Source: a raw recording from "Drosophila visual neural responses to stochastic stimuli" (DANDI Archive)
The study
The authors image neurons of the motion-detection circuit in the optic lobe of living flies during visual stimulation. They manipulate single cell types feeding the direction-selective T4 (light edges) and T5 (dark edges) cells, to ask how input timing sets speed tuning.

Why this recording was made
It is one of many across genotypes, not chosen for what it shows. In this female, tetanus toxin blocks synaptic output of the amacrine cell CT1, which inhibits T4. T4 and T5 express GCaMP6f, brighter when calcium rises (two-photon, 930 nm). Left: fluorescence, fixed contrast. Right: dF/F against each pixel's 25th percentile in this clip, from -57.6% (black) to +292.5% (white), dim pixels damped. The clip covers 0 to 59.69 s, the first 780 of 12762 raw frames, four averaged per frame (about 0.31 s), assuming 13 Hz; the series header says 3 Hz. Smoothed by 1 px, enlarged 2x; scale and orientation unknown. Stored frames appear motion-corrected; 33 raw frames were moved back, so black margins, jumps and bright edges can be artefacts. Stripes or uniform flicker are probably stray stimulus light. Stimulus content and timing are not stored.

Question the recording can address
Does T4/T5 fluorescence change during the clip, and if so where and when?

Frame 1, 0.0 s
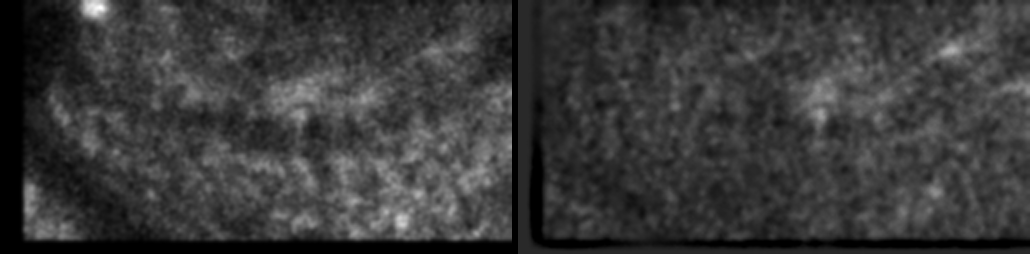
T4 and T5 are the fly's first strongly direction-selective neurons along the motion pathway. T4 dendrites in the medulla compare light-edge signals from neighbouring points in space, T5 dendrites in the lobula do the same for dark edges, and both send axons to the lobula plate, where four layers each receive cells tuned to one of four directions. Direction selectivity depends on excitation and inhibition arriving with different delays. CT1, a wide-field amacrine cell, supplies some of that inhibition to T4 and is the only known GABAergic columnar input to the base of T5 dendrites (PMC6338461). Here tetanus toxin cleaves synaptobrevin in CT1 and so blocks its vesicle release. T4 should keep other inhibitory inputs such as Mi4, C3 and Mi9, while T5 has fewer to fall back on. The experiment asks how losing this one input changes responses and speed tuning.

GCaMP6f outlines curved, layered neuropil with a dimmer gap between bands, probably T4/T5 axon terminals in lobula plate layers, although the orientation is unknown and individual cells cannot be resolved. The clip opens with some cells already active: a patch in the middle of the upper band and a short process reaching into the gap stand at a dF/F of about 0.7 to 1.0, and a thin streak further along the band is raised too. The upper band as a whole is about a third above its quiet level. This is well above noise, but one frame cannot show when it began or tie it to a stimulus.

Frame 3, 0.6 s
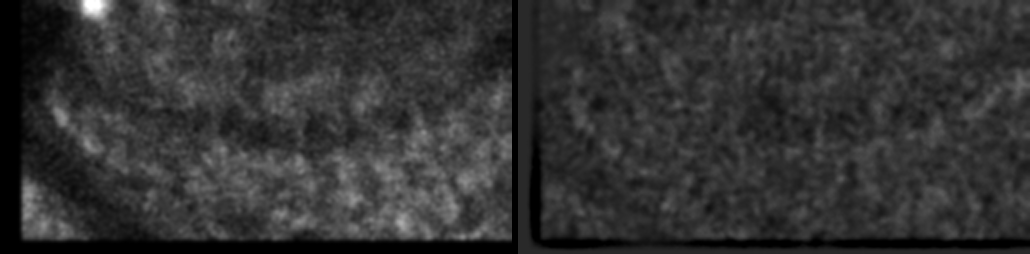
The terminals in the middle of the upper band return toward resting calcium: their dF/F halves from about 0.7 to 0.4 by 0.3 s and is near 0.2 at 0.6 s, while the thin streak further along the band fades as well. The short process reaching into the dim gap falls in step, from about 1.0 to 0.5 to 0.1, as expected if it belongs to the same active cells.

This stepwise fall favours the tail of a brief calcium transient over single-frame noise. It is probably what remains after calcium entry stops, as pumps and buffers clear calcium and GCaMP6f releases it; in other neurons the sensor falls within a few hundred milliseconds, so the cells' electrical response may have ended sooner.

Both bands also dim as a whole, the upper from about a third above its quiet level to under a tenth and the lower from about 17% to 8%. A more widespread response ending just as the clip starts would do this, but a small change in focal depth or illumination would too. Nothing here shows an effect of silencing CT1.

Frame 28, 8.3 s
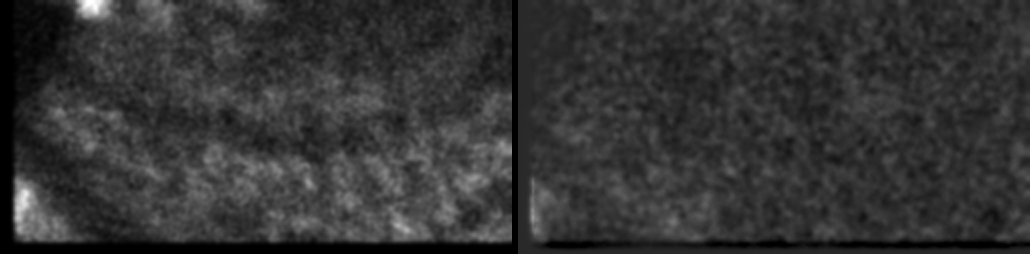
T4 and T5 terminals stay close to resting calcium for nearly eight seconds, with no sustained or band-wide rise. A faint rise in the upper band at 7.1 s has largely gone by 8.3 s and is no stronger than the surrounding flicker. This fits cells that respond mainly to moving edges and are probably receiving little effective motion drive now, although the stimulus is unknown. Losing CT1 inhibition does not set off obvious spontaneous bursts here, because excitation is probably still needed and other inputs, such as Mi4 and Mi9 onto T4, can still inhibit. A steadily raised calcium level would be invisible, since dF/F uses each pixel's own baseline.

At 8.3 s this quiet ends: the separate neuropil across the dark gap from the lower band brightens by about 40% in its brightest part within one frame, with a fainter rise in the adjoining part of the band. It may hold T4 or T5 dendrites. The tissue stays aligned and the neuropil keeps its layout, so calcium entry is the more likely reading, although a small change in depth could add to it.

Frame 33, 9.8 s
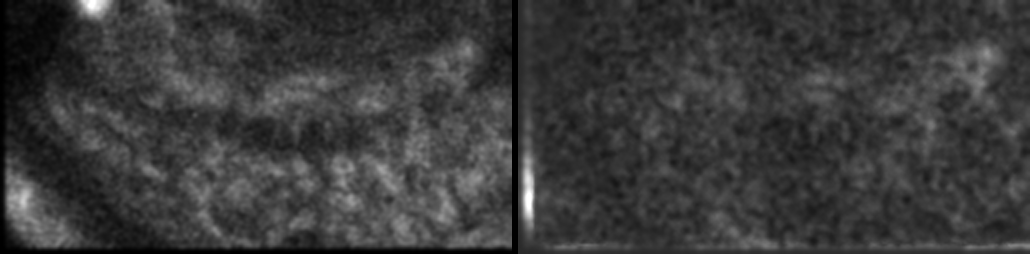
Processes in the separate neuropil complete a sharp, strong transient, probably calcium entering T4 or T5 cells there. Their brightest part doubles at 8.6 s, is still about 60% up at 8.9 s and falls to about 25% by 9.8 s. The end of the lower band nearest to it rises modestly at 8.6 to 8.9 s and fades by 9.2 s. Brain movement explains this less well: sideways displacement stays small, and the lower band's pattern is altered at 8.6 s but back by 9.2 s, as if some processes lit up and dimmed again. A brief change in depth cannot be excluded.

As that signal falls, terminals at the far end of the upper band, away from the neuropil, begin to rise: a thin process at 9.2 s becomes a broader patch at a dF/F of about 0.7 by 9.8 s. A focal change affecting the whole plane would more likely move both sites together, so the opposite time courses favour separate local responses.

Other flies in this study also leave a quiet period at about 8.6 to 11.4 s, so a shared visual stimulus has probably just begun. Its content is not stored, and nothing here isolates the loss of CT1 output.

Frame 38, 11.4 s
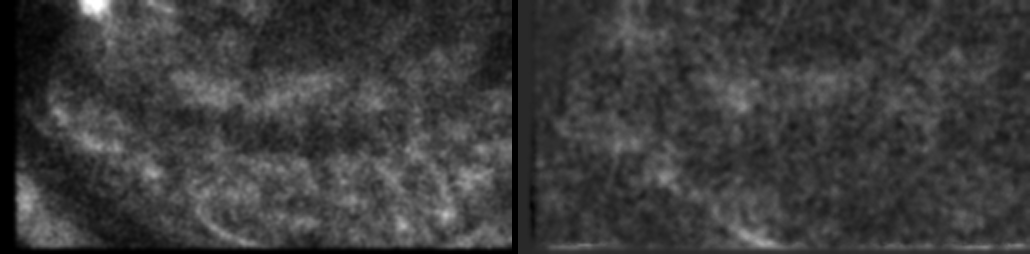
A few terminals at the far end of the upper band stay raised to about 10.5 s, then fade quickly and are near a third of that level by 11.1 s. Lasting over a second, this patch is more than flicker. As it fades, the middle of the same band rises at 10.5 to 10.8 s, and a thin process crossing the gap below the far end brightens briefly at 10.8 s. By 11.4 s the neighbouring part of the band, further toward the separate neuropil, has risen in turn. Meanwhile the upper band as a whole climbs to about a quarter above its quiet level, so the local peaks ride on a broader rise.

Because lobula plate terminals are arranged retinotopically, this order from the far end inward could reflect a moving edge reaching successive T4 or T5 cells. The lower band keeps its layout until 11.1 s, so drift alone is a weaker explanation for the early steps. At 11.4 s, however, the lower band's outer edge brightens together with its curved process and the fine pattern changes, so the focal plane may be shifting then. Neither the direction of motion nor an effect of silencing CT1 can be claimed.

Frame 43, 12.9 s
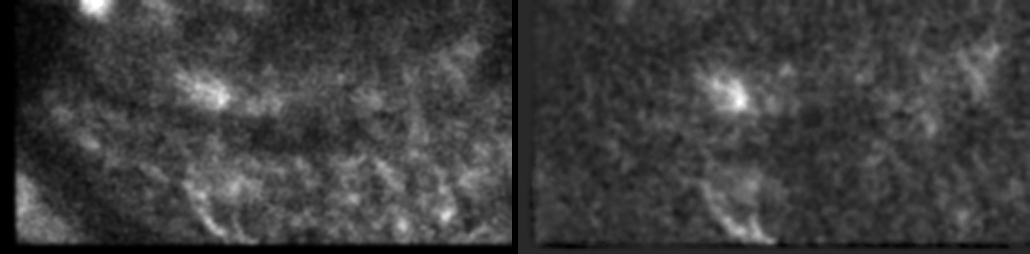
A small cluster of T4 or T5 terminals in the upper band, on the side nearer the separate neuropil, is now probably taking up calcium, the strongest rise in either band so far. The weak rise of 11.4 s halves by 11.7 s, which weakens the earlier idea of activity spreading steadily along the band. Compact spots then rise briefly in the lower band's outer part on the same side at 12.0 to 12.3 s, with small spots in the upper band too. The cluster jumps from a dF/F of about 0.5 to 1.4 between 12.3 and 12.6 s and holds that level at 12.9 s. A rise within one frame is quick enough for GCaMP6f, and the plateau suggests calcium entry continuing for several tenths of a second, perhaps because these cells share a small region of visual space.

The cluster brightens where the band was already visible while its neighbours do not, which favours calcium over refocusing. The lower band's curved process rises in the same frame, so it may be a neurite of cells active together, although it also appears forked and may partly be coming into focus. Terminals at the band's far end rise again as well. None of this can be assigned to lost CT1 inhibition.

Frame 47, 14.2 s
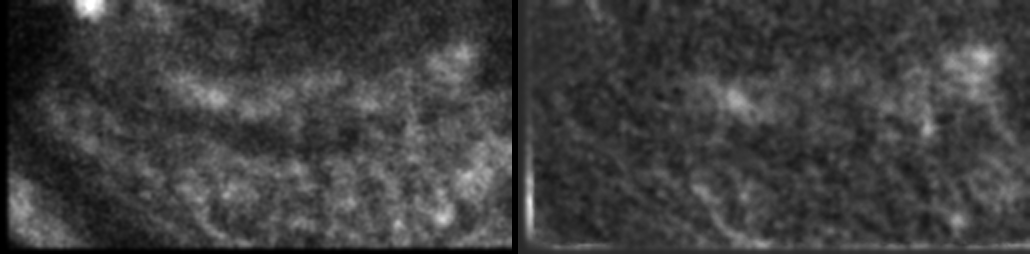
The terminals in the upper-band cluster are partly clearing their calcium. They stay near their peak at 13.2 s, fall by a quarter at 13.5 s and are at a little over half the peak by 13.8 s, where they remain at 14.2 s. A fall by half over roughly half a second fits calcium extrusion and GCaMP6f unbinding after entry has slowed, and the level that remains suggests that entry has not stopped. The lower band's curved process fades over the same period, again in step with the cluster, so it may belong to the same active cells, although changing focus may contribute.

Meanwhile, terminals at the band's far end dip at 13.2 s, then rise from 13.5 s into a broad patch whose dF/F passes 1 by 14.2 s, with a thin process below it also raised. The far edge of the lower band brightens with them. Cells there are probably taking up calcium again, perhaps driven from another part of visual space. A similar patch appeared at this end around 10 s, so the same cells may be responding again, though the same structures returning to focus would look alike.

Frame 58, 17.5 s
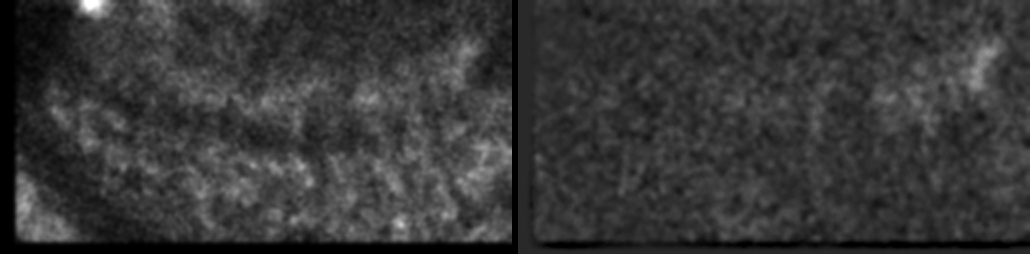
T4 or T5 terminals across the upper band rise again, and those at its far end hold raised calcium for about three seconds. At 14.5 s the earlier cluster recovers to over three quarters of its first peak for one frame, together with the far end and a patch at the far edge of the lower band. The cluster then falls back, while the far end condenses into a bright, forked structure by 15.4 s, peaks near 16.3 s and drops to about half by 17.5 s. GCaMP6f decays much faster than this, so a real signal would need continued or repeated calcium entry, perhaps from sustained or repeated visual drive.

Other processes join. A short neurite bridging the gap, probably an axon segment, is clear from 16.0 to 16.9 s and faint by 17.5 s. The far lower-band patch is strong from 15.7 to 16.6 s. The cluster rises a little again at 16.3 s, together with terminals nearer the far end, but it fades sooner than they do, which suggests that local groups of cells are partly independent.

At 17.5 s all of them drop together, and part of the lower band's curved process is lost, so refocusing may contribute to that step. None of this isolates an effect of silencing CT1.

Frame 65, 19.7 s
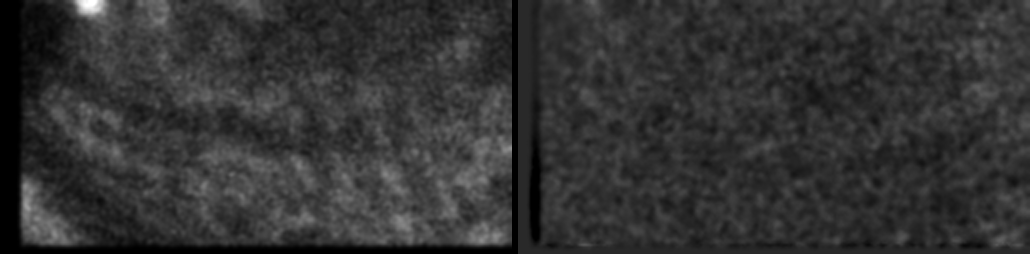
The far-end terminals and the neurite bridging the gap become active again before the whole upper band returns to rest. The neurite reappears at 17.8 s as the far end brightens, reaches its highest level of the clip so far at 18.2 s, and a compact group of terminals between them joins strongly in the same frame. All three persist at 18.5 s, are weak or gone by 19.1 s, and the upper band is near baseline by 19.7 s.

Calcium entry probably resumed in these cells and then stopped, since a fall within about 0.9 s is plausible for extrusion and GCaMP6f unbinding. The same structures returning together would fit repeated drive to one group of cells.

The end is wider than these groups: the upper band has averaged about a quarter to 45% above its quiet level since 11 s, with a smaller rise in the lower band, and both fall to rest between 18.5 and 20 s. Loss of drive to many T4 and T5 cells would do this. The lower band keeps its layout through the fall, so movement is a weaker explanation, although fine detail is briefly softer at 19.7 s and a depth change may add to the last step.

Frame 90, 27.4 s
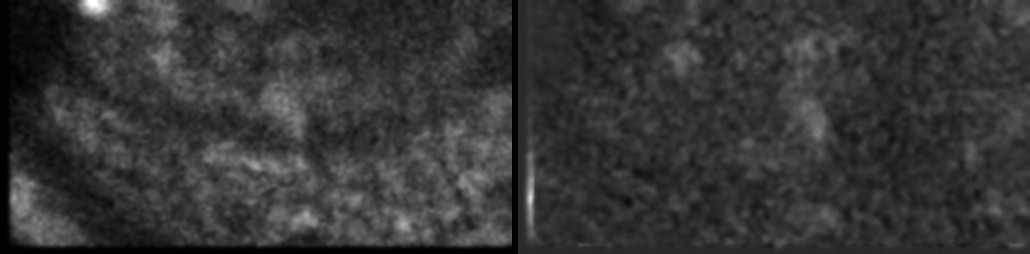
T4 and T5 terminals rest near baseline until about 22.2 s, and then small groups rise one after another. The end of the lower band nearest the separate neuropil brightens as a compact spot at 23.4 s and is back near baseline by 24.9 s, as expected of a brief calcium transient in a few processes. Terminals in the middle of the upper band are faintly raised at 26.2 s and clearly so at 27.4 s, when a tapered structure reaches into the gap and a weaker patch lies deeper in the band. A separate group nearer the neuropil rises too.

The mid-band signal runs across the band rather than along it, so it could be one cell's axon and terminal, or terminals sharing a retinotopic position.

The frame offset is steadier after 22.2 s, which makes sideways drift a weaker explanation, but new strands in the lower band leave a change in depth possible. Stimulus drive and lost CT1 inhibition remain untested.

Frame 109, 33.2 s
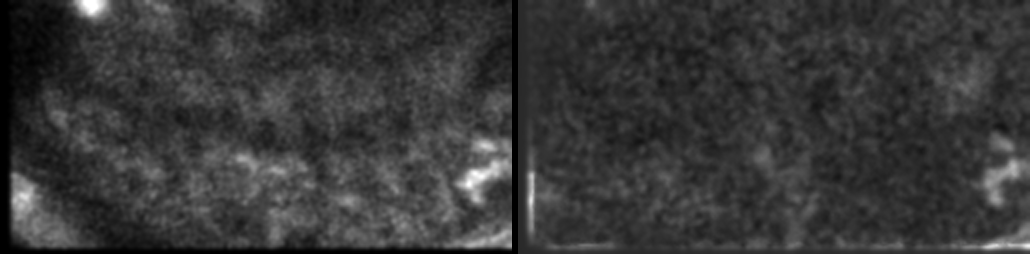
The mid-band terminals and their tapered process peak at 27.7 s and clear their calcium within about 0.6 s, back near baseline by 28.3 s. The group nearer the separate neuropil behaves differently: it brightens again to its peak at 28.9 s and is only weakly raised from 29.5 s. That difference supports local groups being partly independent, since a common loss of focus should dim them together. A compact spot toward the far end of the lower band then flashes, appearing at 29.5 s, peaking at 29.8 s and almost gone by 30.2 s, as a brief calcium transient in one terminal or a few neighbours would. Both bands are quiet at 31.4 s, apart from a weak, diffuse rise in the upper band at 32.3 to 32.6 s.

Activity then returns at several sites. A branched set of processes at the far end of the lower band starts to rise at 32.9 s and is strong at 33.2 s, and the separate neuropil climbs over the same frames to about a third above baseline. GCaMP6f can rise this fast, and the lobed shape could be one T4 or T5 arbor or a few adjoining terminals. The gap between the bands blurs and a bright strand appears along the nearby edge, so a focal change may contribute. The neuropil last rose like this at 8.6 s. None of it can be attributed to lost CT1 output.

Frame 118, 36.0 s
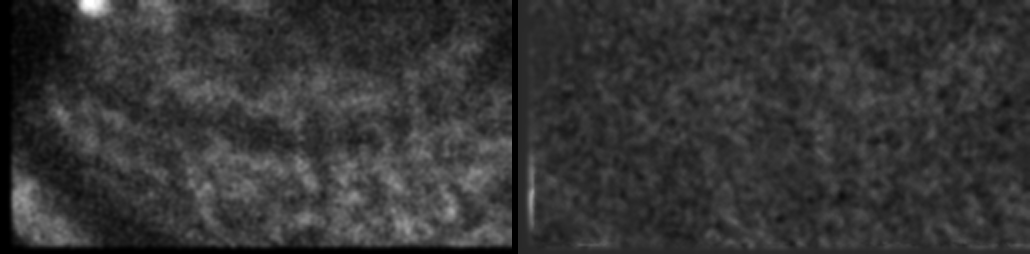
T4 or T5 processes at several sites rise and clear in quick succession. The branched processes at the far end of the lower band lose over half of their signal in about 0.6 s and are near baseline by 34.5 s, a pace that fits calcium extrusion and GCaMP6f unbinding. The lower band's end nearest the separate neuropil brightens sharply for one frame at 33.5 s. The separate neuropil peaks at 33.8 s, about 55% up in its brightest part, and is back to rest by about 35 s. Next, a diffuse group on the outer side of the upper band, away from the gap, rises strongly at 34.2 s, lingers to 34.8 s and is weak by 35.1 s, and a thin lower-band process joins at 34.5 s.

The tissue slips sideways by a small amount at 33.8 s, giving paired light and dark edges, but the sites peak at different times, which a single movement would not produce. The bright strand along the nearby edge persists to 34.5 s while the arbor has faded, so the two did not simply share a focus.

The neuropil's peak comes about 25 s after its peak at 8.6 s and has a similar shape, so these bouts may follow a repeating stimulus. By 36.0 s both bands rest near baseline and the gap is distinct, so loss of CT1 output evidently does not keep these cells continuously bursting.

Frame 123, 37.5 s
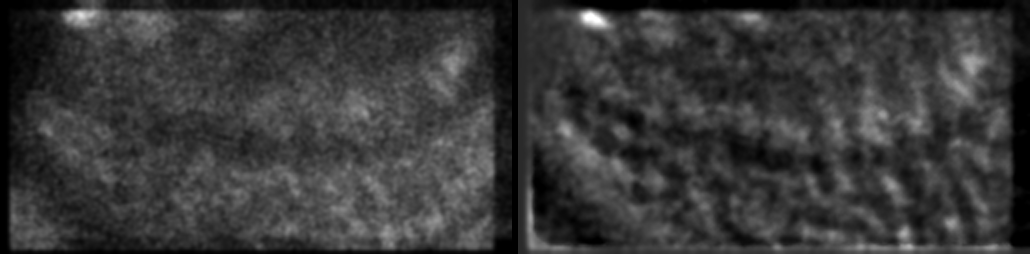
A few T4 or T5 terminals at the far end of the upper band are probably beginning to take up calcium again, after both bands had rested near baseline. They rise weakly and diffusely at 36.6 s, including along the band's outermost process, and that process remains faintly raised through 36.9 and 37.2 s while most of the lower band does not change.

At 37.5 s the brain, or its correction, jumps. The paired light and dark edges across both bands and around the separate neuropil are displaced structures, not a burst of activity. The outermost process is the exception worth noting: it moves with the rest of the tissue but is itself brighter in fluorescence, while the lower band looks blurred and duller. Uniform sideways motion would not do that, so calcium entry is plausible, perhaps in cells sharing a region of visual space. A depth change during the jump could also bring this process into focus, and nothing here tests lost CT1 inhibition.

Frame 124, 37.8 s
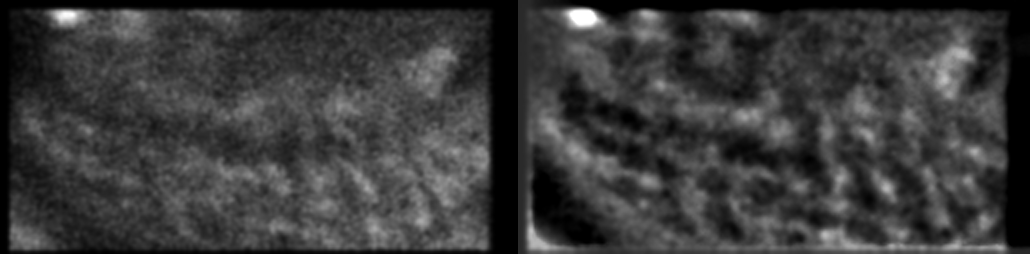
The brain is still being displaced, carrying the T4 and T5 processes sideways together, so most of this change is mechanical and not calcium entry. The outermost process at the far end of the upper band is the exception. Allowing for the shift, its dF/F has risen from about 0.5 before the jump to 0.9 at 37.5 s and just over 1 now, while most of both bands has not risen with it. The lower band has regained its fine strands and matches its usual layout, so a large change in depth is unlikely to explain one process brightening. Calcium is therefore probably entering those terminals, continuing the weak rise that began before the jump, although a small tilt could still help.

The strongest dF/F signal comes from a compact structure at the field's edge, beyond the end of the upper band nearer the separate neuropil. It also shifts with the brain and was probably carried into view, so its intensity cannot be read as a response. Nothing here bears on lost CT1 inhibition.

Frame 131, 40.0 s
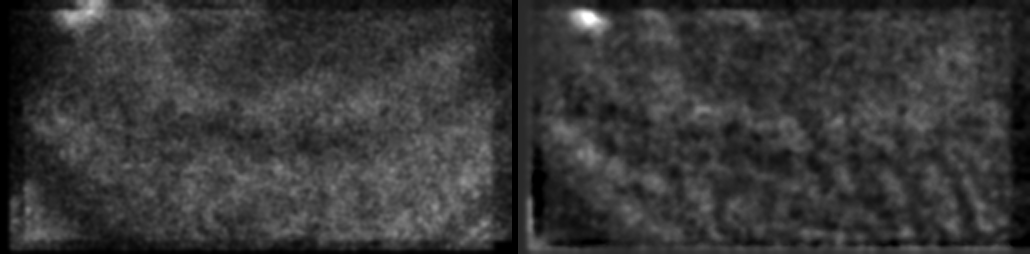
The terminals at the far end of the upper band are probably clearing calcium. Allowing for the displacement, their dF/F falls from about 1.05 at 37.8 s to 0.7 at 38.2 s, about half the peak at 38.5 s and 0.3 by 39.1 s, where it levels off, while the tissue stays close to its displaced position. Halving in about 0.7 s fits extrusion and GCaMP6f unbinding as calcium entry dies away. The patch rises and fades in place while the lower band keeps its layout, so a calcium transient is the best reading.

The two spots that look raised at the end of the lower band nearest the separate neuropil are steadily bright processes carried sideways: in the tissue's own frame they stay near baseline throughout. They show no calcium entry.

At 40.0 s the brain shifts again, probably back toward its earlier position. The smeared edge structure and the field-wide weakening of dF/F contrast therefore reflect movement, not synchronous silencing of T4 and T5.

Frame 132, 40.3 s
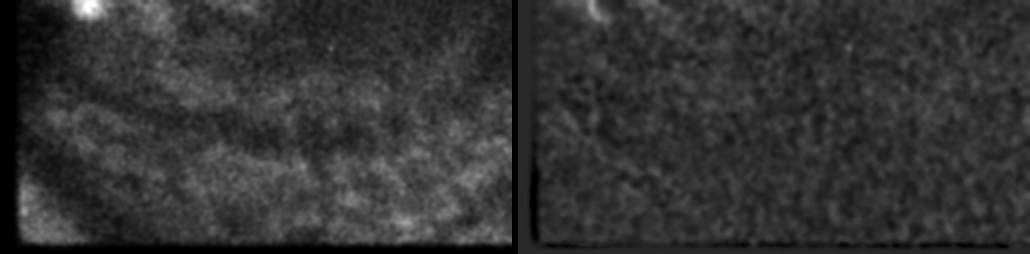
The brain has settled back into its usual position, and T4 and T5 terminals throughout both bands rest near baseline calcium. The bands and the gap between them are distinct again, the separate neuropil is back in view beside the lower band, and dF/F is almost flat, so the tissue now closely matches its own baseline layout. This confirms that the smearing at 40.0 s was movement.

The apparent spots at the end of the lower band nearest that neuropil leave only faint thin lines, as expected of displaced structures. The compact structure at the field's edge stays bright in fluorescence but keeps only a thin crescent in dF/F, so it is probably a steadily bright process that was displaced, not a responding cell.

The far end of the upper band is quiet too. Its signal had already fallen while the tissue was still displaced, so its terminals had probably cleared their calcium before the brain returned. With both bands at rest, movement alone evidently does not excite these cells in a lasting way.

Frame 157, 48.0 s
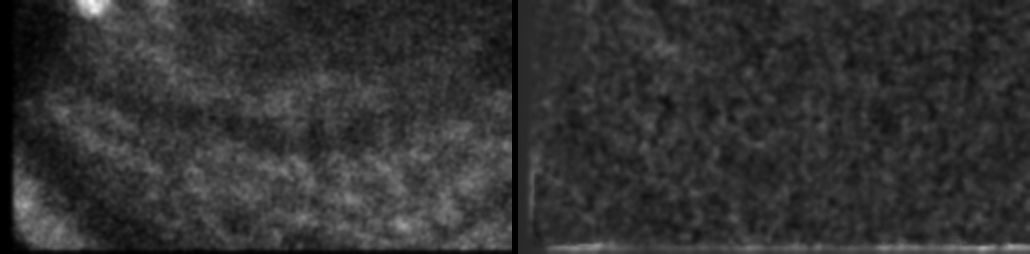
A few T4 or T5 processes at the end of the lower band nearest the separate neuropil probably take up calcium, while most cells stay near rest. They are raised to about half their peak at 41.5 s, dip, climb from 42.5 s to a bright compact pair of spots with a dF/F near 1 at 42.8 s, and decline over about a second. The neighbouring band holds its layout and barely changes, which favours local calcium entry over displacement. The same end brightened at 23.4 and 33.5 s, so these cells are probably driven repeatedly, although the intervals are uneven and a bright process dipping into focus could look similar.

A small group of terminals toward the far end of the upper band rises modestly from 40.9 s to a maximum at 41.5 s, is down by 42.5 s as the lower-band spots climb, and returns in the same place at 46.5 to 47.4 s. Its separate timing again suggests partly independent local inputs.

By 48.0 s both bands are near baseline. The bright strips along the margins are correction artefacts, and nothing here isolates lost CT1 inhibition.

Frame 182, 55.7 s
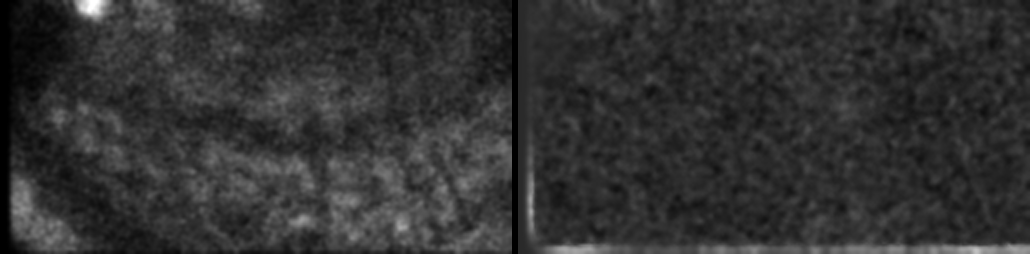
Small groups of T4 or T5 terminals in the upper band probably take up calcium and then recover. A branched patch toward the far end brightens abruptly at 49.2 s in both fluorescence and dF/F, and terminals in the middle of the band and a compact spot nearer the separate neuropil rise weakly from 48.9 to 49.2 s too. The far patch then declines slowly, while the neuropil-side spot grows to its peak at 50.2 s. By 51.7 s the far and middle groups are near baseline. The neuropil side is active once more: a slender process there brightens from 52.3 s, is clear at 52.6 s and is gone by 53.5 s, a transient of about a second.

The peaks run from the far end toward the neuropil, but the groups start almost together, so separate local inputs of different duration fit better than one edge crossing successive retinotopic positions. The lower band keeps its layout throughout, which makes a depth change a weak explanation.

By 55.7 s both bands are near rest, again showing no continuous bursting without CT1 output, though its specific effect remains untested.

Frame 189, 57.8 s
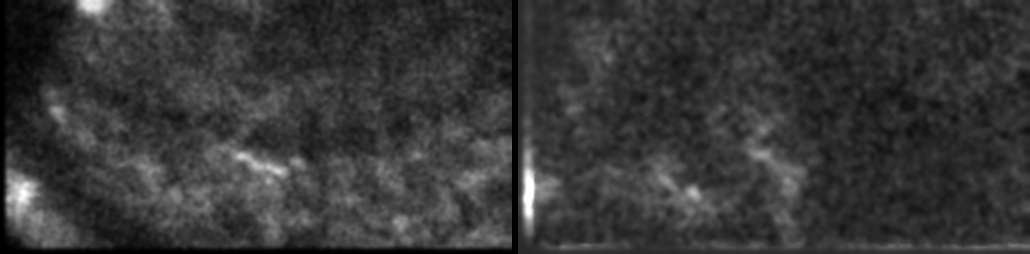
Processes in the lower band probably take up calcium in the clip's clearest response there since the arbor at 33.2 s. Both bands rest near baseline to 57.2 s. By 57.5 s a slender, slanting process at the lower band's inner edge, beside the gap, has brightened sharply in fluorescence and dF/F. It stays in place at 57.8 s, with weaker signal reaching into the gap and across the band, as one cell's axon and terminal, or neighbours sharing a retinotopic position, might look.

A second group nearer the separate neuropil rises in the same two frames, with a compact spot by 57.8 s, and the lower band's end nearest the neuropil brightens at 57.5 s and then eases. The far half stays flat, so drive is local.

The separate neuropil itself begins to rise, to about a third above baseline at 57.8 s. It also rose near 8.6 and 33.8 s, so its bouts come roughly every 24 to 25 s. Other flies in this study, including ones with CT1 intact, are also active at about these times. A stimulus shared between recordings is therefore the best explanation, and depth or tilt a weaker one, but the movie cannot say what the stimulus was or what lost CT1 inhibition changed.

